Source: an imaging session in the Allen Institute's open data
# When arousal bottoms out, some fast inhibitory cells of visual cortex surge while others turn down

Forty-one times in an hour, while this mouse sat still and its pupil shrank, a set of parvalbumin (PV) interneurons in four visual areas surged together for about four seconds. Other PV cells, some only a few cell bodies away, turned down. Then the pupil widened and the episode was over. When the mouse moved, the division vanished and nearly all the cells rose together.

PV cells are often treated as a single pool that follows the average activity around it. Here they behaved like a pool during movement, but not at the low end of arousal, and not in their responses to visual motion. These observations come from one session in one mouse.

## The cells and the experiment

Most cortical PV cells are fast-spiking basket cells. They collect excitation from many nearby pyramidal neurons and return inhibition to their cell bodies, limiting how strongly and when those neurons fire. The wiring is dense but not indiscriminate: a PV cell most strongly inhibits the pyramidal cells that excite it strongly and share its visual preferences (Znamenskiy et al., 2024, Neuron).

In this Allen Institute OpenScope session, a five-month-old male mouse expressed the calcium indicator GCaMP6s in PV cells. Two-photon imaging followed 68 distinct cells in layer 2/3, 150–270 µm deep, for 63 minutes. Twenty lay in primary visual cortex (V1). The rest lay in three higher visual areas: 20 in the anterolateral (AL), six in the anteromedial (AM) and 22 in the posteromedial (PM).

The head-fixed mouse watched 1,989 one-second displays of moving dots. Dots filled the screen, or only a small patch, or moved one way in the patch and another way around it. The full field drifted front-to-back, back-to-front or upward, names that assume the standard screen placement. Four successive blocks varied coherence (the fraction of dots moving together), density, speed and patch size. Twelve minutes of flashed spots ended the session. The mouse turned its wheel only 8% of the time, mostly in short shuffles.

Activity is given as a percentage of each cell's baseline fluorescence, a slow stand-in for firing. A "visual response" is the extra activity evoked by the full field over the patch alone, including any response to the brighter screen. The full field was the stronger stimulus for 55 cells and the weaker for eight.

## 1. PV cells in four areas surge together at the troughs of arousal

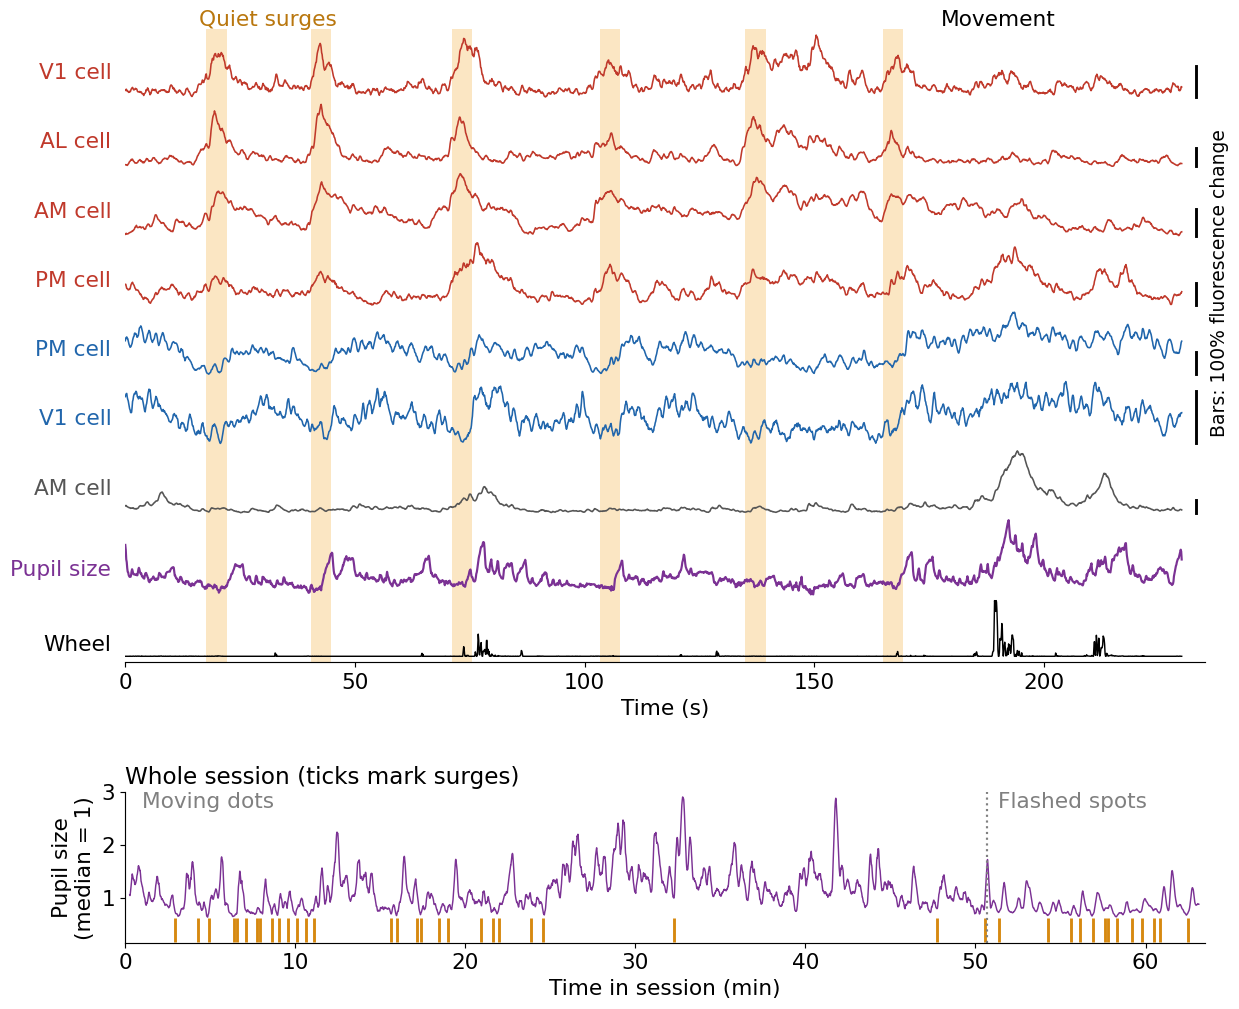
The shaded bands mark the quiet surges. Red cells join them, blue cells dip, and the grey cell waits for movement. The surges were clearest in two AL cells, which brightened by 130% and 157% and serve here to time the events. Eleven further peaks in these two cells came with movement and are not counted. The strongest partners in V1, AM and PM brightened by 120%, 92% and 80%, and each rose in at least 38 of the 41 surges. On average the four areas peaked within half a second of one another. A surge lasted a median of 4.4 seconds at half height, and the median interval was 40 seconds.

The pupil, a standard gauge of arousal, was unusually small at these moments: typically at the 6th percentile of its diameter over the session. It narrowed by 16% in the preceding seconds. After the peak it widened in 38 of 41 cases, by 22% on average, about twice the rebound seen at other times when it was equally small. The link also ran in reverse, since 63% of the deepest pupil troughs in the still mouse came with a surge. The pupil responded strongly to screen brightness too, but it still narrowed and rebounded around surges during the flashed spots, when no bright fields came and went.

Surges followed the animal's state on a longer scale too. There were 25 in the first 25 minutes. There was only one in the next 23 minutes, when the dots were always fully coherent, the pupil was 37% wider and the mouse moved more. They returned as the pupil shrank again.

No particular stimulus was needed. Thirteen surges occurred during the flashed spots, and one during a pause with no stimulus. Such widespread timing probably requires a shared source, such as the thalamus or a brief lapse in the neuromodulators that sustain wakefulness. Neither was recorded.

## 2. Some cells turn down before the others rise

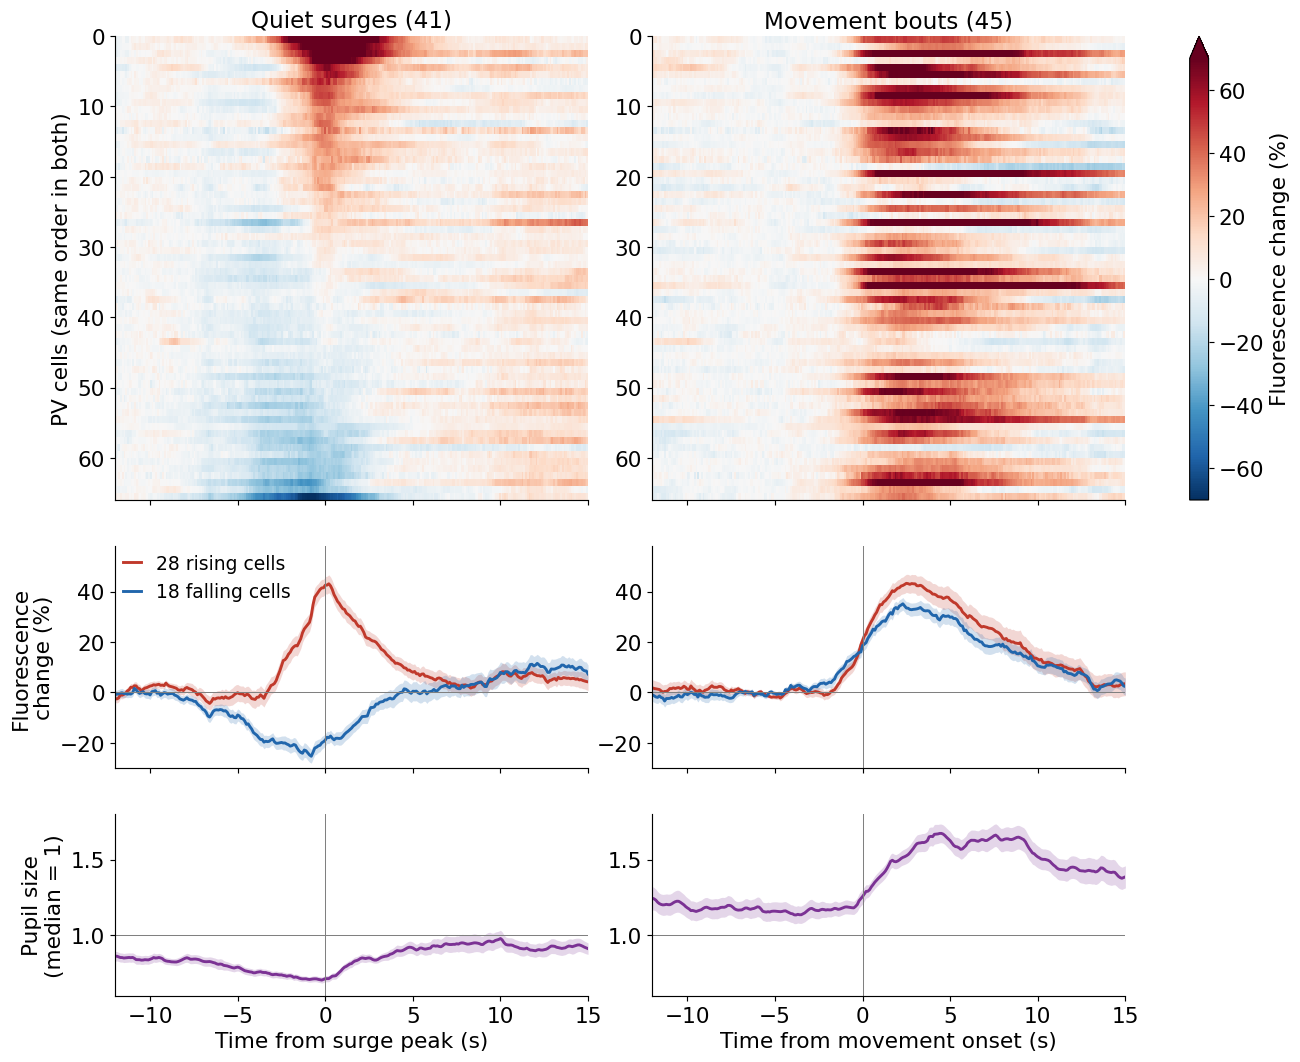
The left column shows the 66 cells that played no part in timing the surges. Of these, 28 rose, by a median of 27%, and 18 fell, by a median of 20%. Falling cells outnumbered rising ones in V1 (nine to four), while rising cells led in AL (ten to four), PM (ten to five) and AM (four to none). The two kinds were intermingled, as close as 42 µm. Their responses formed a graded range with a few extreme members, so they need not be two cell types.

Each cell kept its role. The pattern across cells was almost identical in alternate surges (correlation 0.97) and similar during dots and spots (0.87). The lone surge without a stimulus matched it as well (0.90). Glow from surrounding axons and dendrites cannot account for it, because the rising cell bodies brightened nearly five times as much as their surroundings. A shift in focus is also unlikely, given a still wheel and cells that doubled in brightness.

The order of events is informative. Falling cells reached half of their decline 3.2 seconds before rising cells reached half of their climb (95% interval, 2.5–4.6 seconds). The early dip was broad: about four seconds before the peak, 57 of the 66 cells were below their previous level, although the rising cells only slightly. PV cells are known to inhibit one another, but inhibition from the rising cells cannot have started a decline that came first. More probably most PV cells lose an excitatory drive as arousal ebbs, and a different input then recruits some of them. The falling cells tended to be more visual, with a median visual response of 12% against 7%, but the groups overlapped too much to be sure.

## 3. During a surge visual responses weaken and the areas pulse together

As a surge built up, the visual response of the non-rising cells dropped to 6%, from 16% in ordinary stillness. This estimate rests on 81 trials and is rough (95% interval, 1–12%). Part of the loss goes with low arousal in general: away from surges, the same cells responded with about 12% when the pupil was equally small.

Meanwhile the mesh of PV axons and dendrites began to flicker. During the flashed spots, its fluctuations at one to three cycles per second were about twice as large inside surges as outside. They also became more alike across areas, with a correlation of 0.67, compared with 0.40 in ordinary stillness and 0.19 during movement.

A small pupil, slow synchronous activity and weak sensory responses together suggest the edge of sleep. Other work shows that head-fixed mice often fall asleep during imaging (Turner et al., 2020, eLife), and that PV activity climbs over the course of slow-wave sleep (Niethard et al., 2021, Journal of Neuroscience). My guess is that each surge is a few seconds of sleep-like thalamocortical rhythm, ended by a small arousal.

One result argues against full sleep. The eye stayed open, and it followed the dots in all 27 trials with enough coherent motion to test while a surge was building. The reflex that steadies gaze kept working while cortical PV cells responded less. Without electrical recordings, the state cannot be named.

## 4. Movement recruits both groups, and matters most in AM

Across 45 bouts of wheel movement, typically lasting 4.6 seconds, 59 of the 68 cells became more active and at most one became reliably less active. The median rise was 34%. As the right column of the figure above shows, the rising and falling cells of the quiet surges now behaved alike. A cell's surge response said almost nothing about its movement response (correlation 0.10). A PV cell can therefore be highly active at both ends of the arousal range.

Movement also nearly doubled the average visual response, from 11% to 21%. That agrees with earlier work in V1, but the near absence of suppressed cells does not. On a grey screen, running suppressed most PV cells at these depths (Dipoppa et al., 2018, Neuron). Brief shuffles during visual stimulation may engage the circuit differently from sustained running, and here the movement cannot be separated from the arousal that came with it.

The areas differed. Movement raised the median cell by 59% in AM, 40% in V1, 34% in PM and 14% in AL. In the typical AL cell the dots predicted 26% of the variance in activity and movement predicted 5%. Among the six AM cells the figures were 1% and 39%. PV cells in this part of AL mainly tracked the screen, while in this part of AM they mainly tracked the animal. A different balance of visual and motor-related input is the likely cause.

Most cells fluctuated continuously, with few isolated events. Their median skewness, a measure of how much rare peaks dominate a trace, was 0.9. The three strongest surge cells reached 2.3–2.7, and two movement-driven AM cells 2.1–2.2. These cells probably looked sparse because their preferred states were rare.

Much of the shared fluctuation was independent of the stimulus. In the still mouse, with the average response to dots set aside, pairs correlated at 0.26 within an area and 0.17 between areas. Which pairs went together was similar during the spots (correlation 0.68) and in four short stimulus-free pauses (0.53), two of which included movement. Coupling in those pauses bore little relation to similarity of visual responses (0.18), although they supplied under a minute of activity.

## 5. Neighbouring PV cells disagree about direction as often as they agree

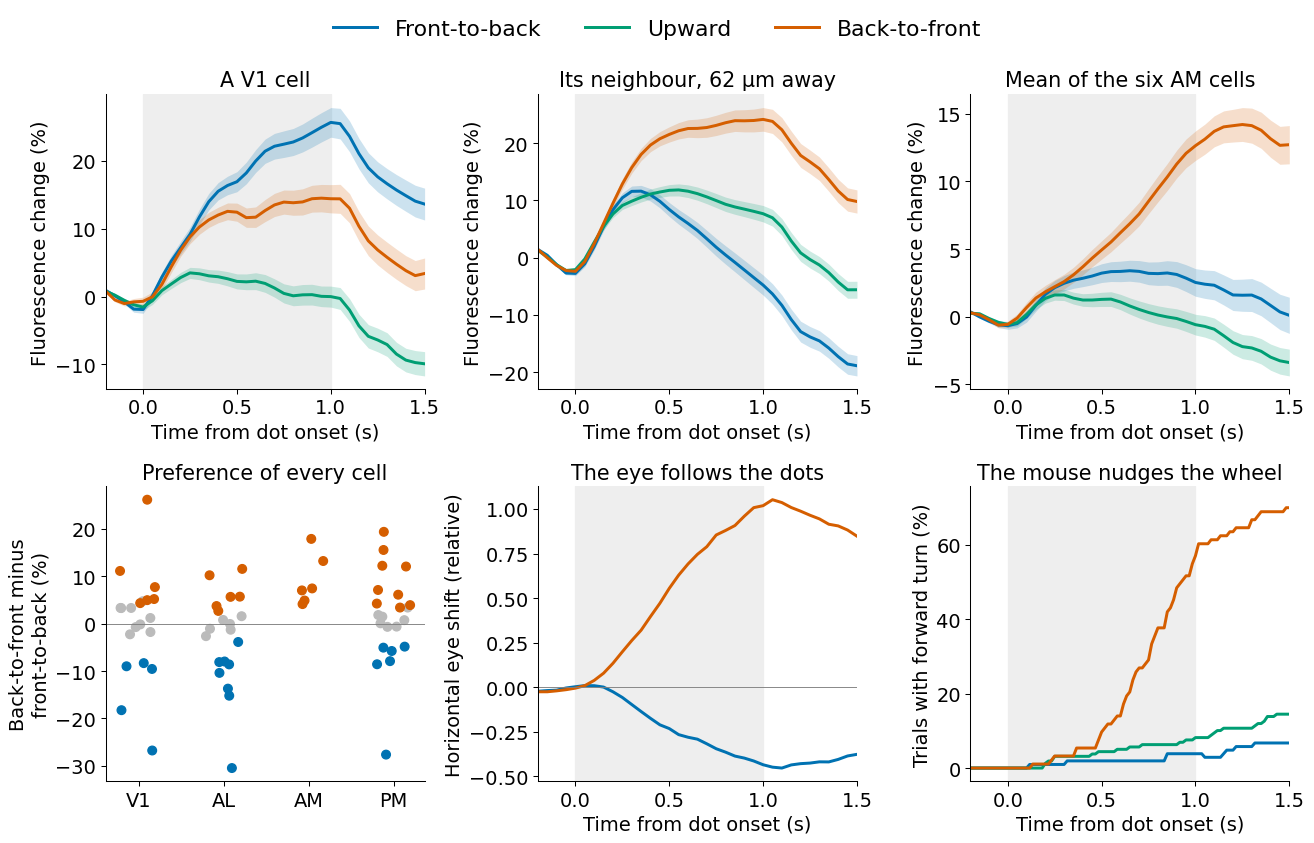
Fifty-seven of the 68 cells distinguished the three directions of fully coherent motion; none did so at zero coherence. Thirty preferred back-to-front, 24 front-to-back and only three upward. Excitatory cells in these areas have a slight bias toward horizontal motion (Sit and Goard, 2020, Nature Communications), which PV cells could inherit and magnify by summing many inputs.

Most preferences were modest. The best and worst directions differed by a median of 6% of baseline fluorescence, and by 35% at most. They were stable, however, with horizontal preferences correlating at 0.91 between the earlier and later dot trials. Together the cells identified the direction on 85% of held-out trials, where chance is 33%.

If each cell simply averaged its neighbourhood, neighbours should agree. Outside AM, pairs of tuned cells at the same depth in the same area shared a horizontal preference 47% of the time, as expected by chance. Pairs within 100 µm did no better, agreeing in 12 of 26 cases. The two V1 cells in the figure lay 62 µm apart and preferred opposite directions. This fits the known selective weighting of pyramidal inputs onto individual PV cells.

The dots also moved the eye, which could create apparent tuning. Yet 46 cells remained tuned after allowing for eye, pupil and wheel movements, and the population still identified 82–85% of trials when the eye followed least. A contribution from the eye remains possible for back-to-front motion, during which it was almost never stationary.

## 6. AM cells favour the direction that makes the mouse react

All six AM cells preferred back-to-front motion. So did eight of nine sampled clusters of PV terminals in the same area, although these may belong to the same few cells. The AM response built slowly and peaked after the dots had gone.

This direction was special for the animal too. The eye followed it 2.4 times as far as it followed front-to-back motion. About half a second after the dots appeared, the resting mouse also began to push the wheel forward by a fraction of a millimetre. It did so on 63% of back-to-front trials, against 5% of front-to-back and 11% of upward trials. A world flowing forward is what an animal sees when it slips backward, so the nudge may be a postural correction.

Because AM cells are so sensitive to movement, their preference might merely echo the nudge. Back-to-front exceeded front-to-back by 9% of baseline fluorescence overall, and this survived at about full strength on trials with no detectable nudge. Muscle tension that never turned the wheel remains a possible explanation.

Cortical neurons that project to the brainstem's gaze-stabilising nuclei prefer this same direction, but they lie mainly in V1 and the areas behind and lateral to it. In the group of areas that includes AM they are sparse and lack the bias (Liu et al., 2023, Nature Communications), so that pathway is an unlikely explanation. One guess is that the AM cells belong to a circuit that registers unintended self-motion. Six cells can only suggest this.

## 7. Coherence lowers V1 responses and raises AM responses, depending on direction

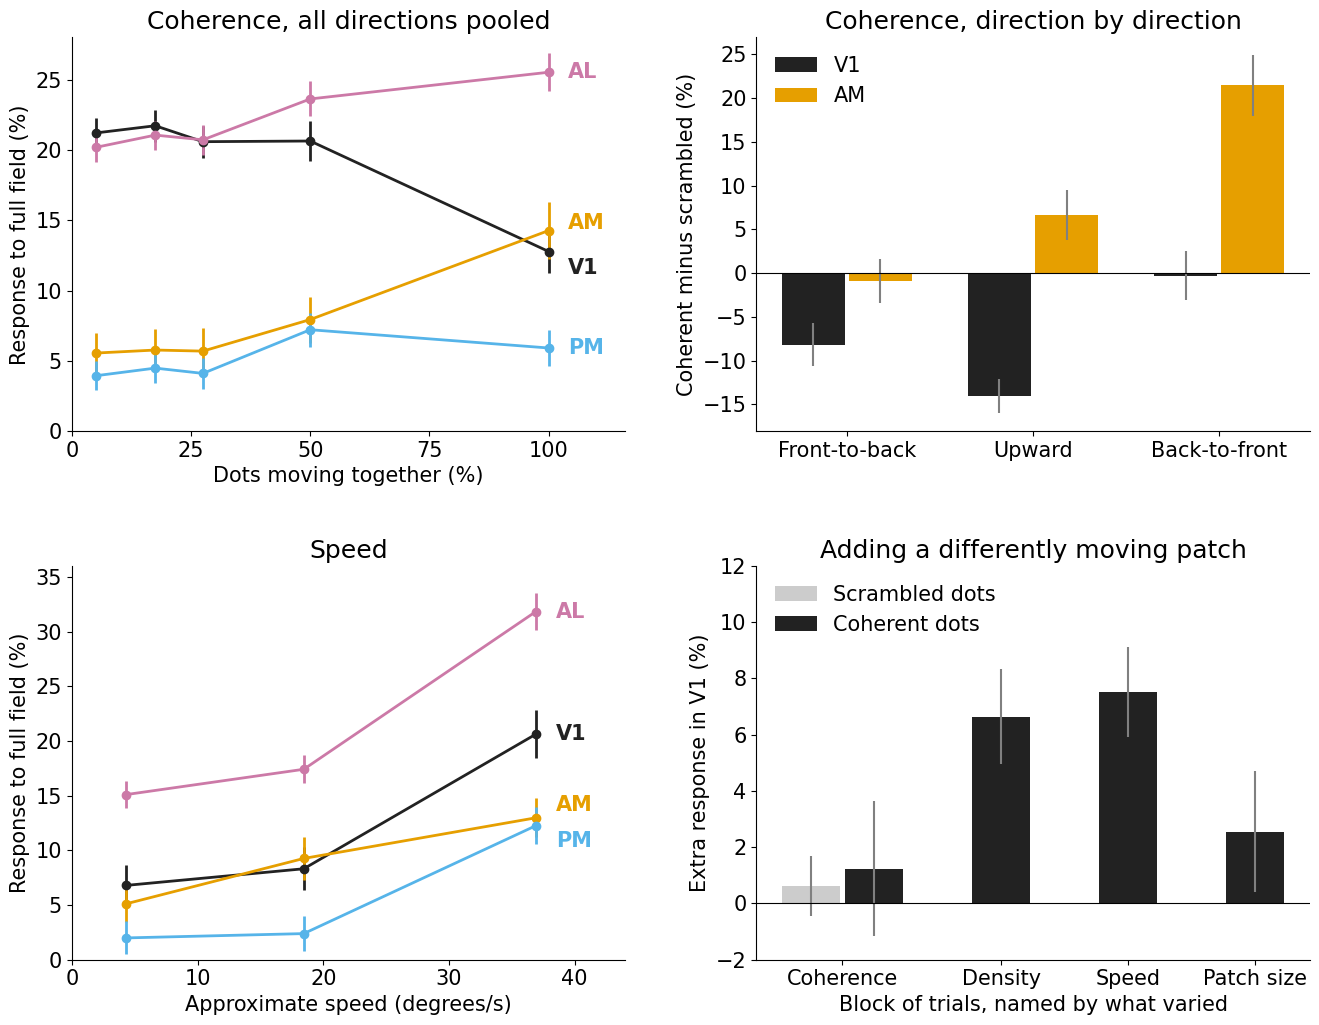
Averaged over all cells, coherence seemed irrelevant: the visual response was 14% for both scrambled and fully coherent dots. That average hid opposite trends. In V1 the response fell from 21% to about 12%, almost entirely between half and full coherence, and 16 of 20 cells declined while one increased. In AM it rose from 6% to 14%, with five of six cells increasing. AL rose modestly and PM changed little, each containing cells of both kinds. Speed acted more uniformly, with 47 cells preferring the fastest dots to the slowest and four the reverse.

Neither trend held for every direction. Compared with scrambled dots, V1 cells lost 14% of baseline fluorescence with upward motion, 8% with front-to-back and nothing with back-to-front. AM cells gained 21% with back-to-front motion, 7% with upward and nothing with front-to-back. Their rise with coherence was thus largely their preference for the direction that also made the mouse react.

Excitatory populations in AM, AL and PM are known to follow coherent motion more strongly than those in V1 (Sit and Goard, 2020). Here the V1 inhibitory cells were on average more active without it. One plausible reason is pooling. Scrambled dots excite pyramidal cells of every direction preference, whereas a single direction excites only some, so a cell that sums across them can receive more from the mixture. Scrambled dots may also flicker more, which could favour cells that like fast change.

Pooling predicts that a second direction should restore some of the lost drive, and the evidence is mixed. Over the first three blocks, a patch moving differently from a coherent background added 6% of baseline fluorescence in V1, with reliable increases in 13 of 20 cells. Across areas, the cells that lost most from coherence gained most from the patch (correlation 0.48, measured on separate trials). But the gain was clear only in the density and speed blocks. In the one block that mixed coherent and scrambled dots, the patch added about 1% to either, though the coherent trials were few. These cells might deliver extra inhibition wherever motions conflict, but the mere presence of the patch could also explain the gain.

Finally, each area was sampled at one site with unmapped receptive fields. Responses to coherent motion are known to be stronger in the lower visual field (Sit and Goard, 2020), so differences between areas could partly reflect the part of the screen each site viewed.

## What this adds up to

In this mouse, the arousal state changed which PV cells were active as well as how active they were. Movement raised nearly all of them. Visual motion engaged them according to individual preferences. The deepest lulls first turned most of them down and then recruited a scattered set spanning four areas. An average over all "stationary" periods would merge that last state with quiet alertness and conceal it. Whether the surging cells are a distinct PV subtype, and whether they inhibit different pyramidal cells, remain open questions.

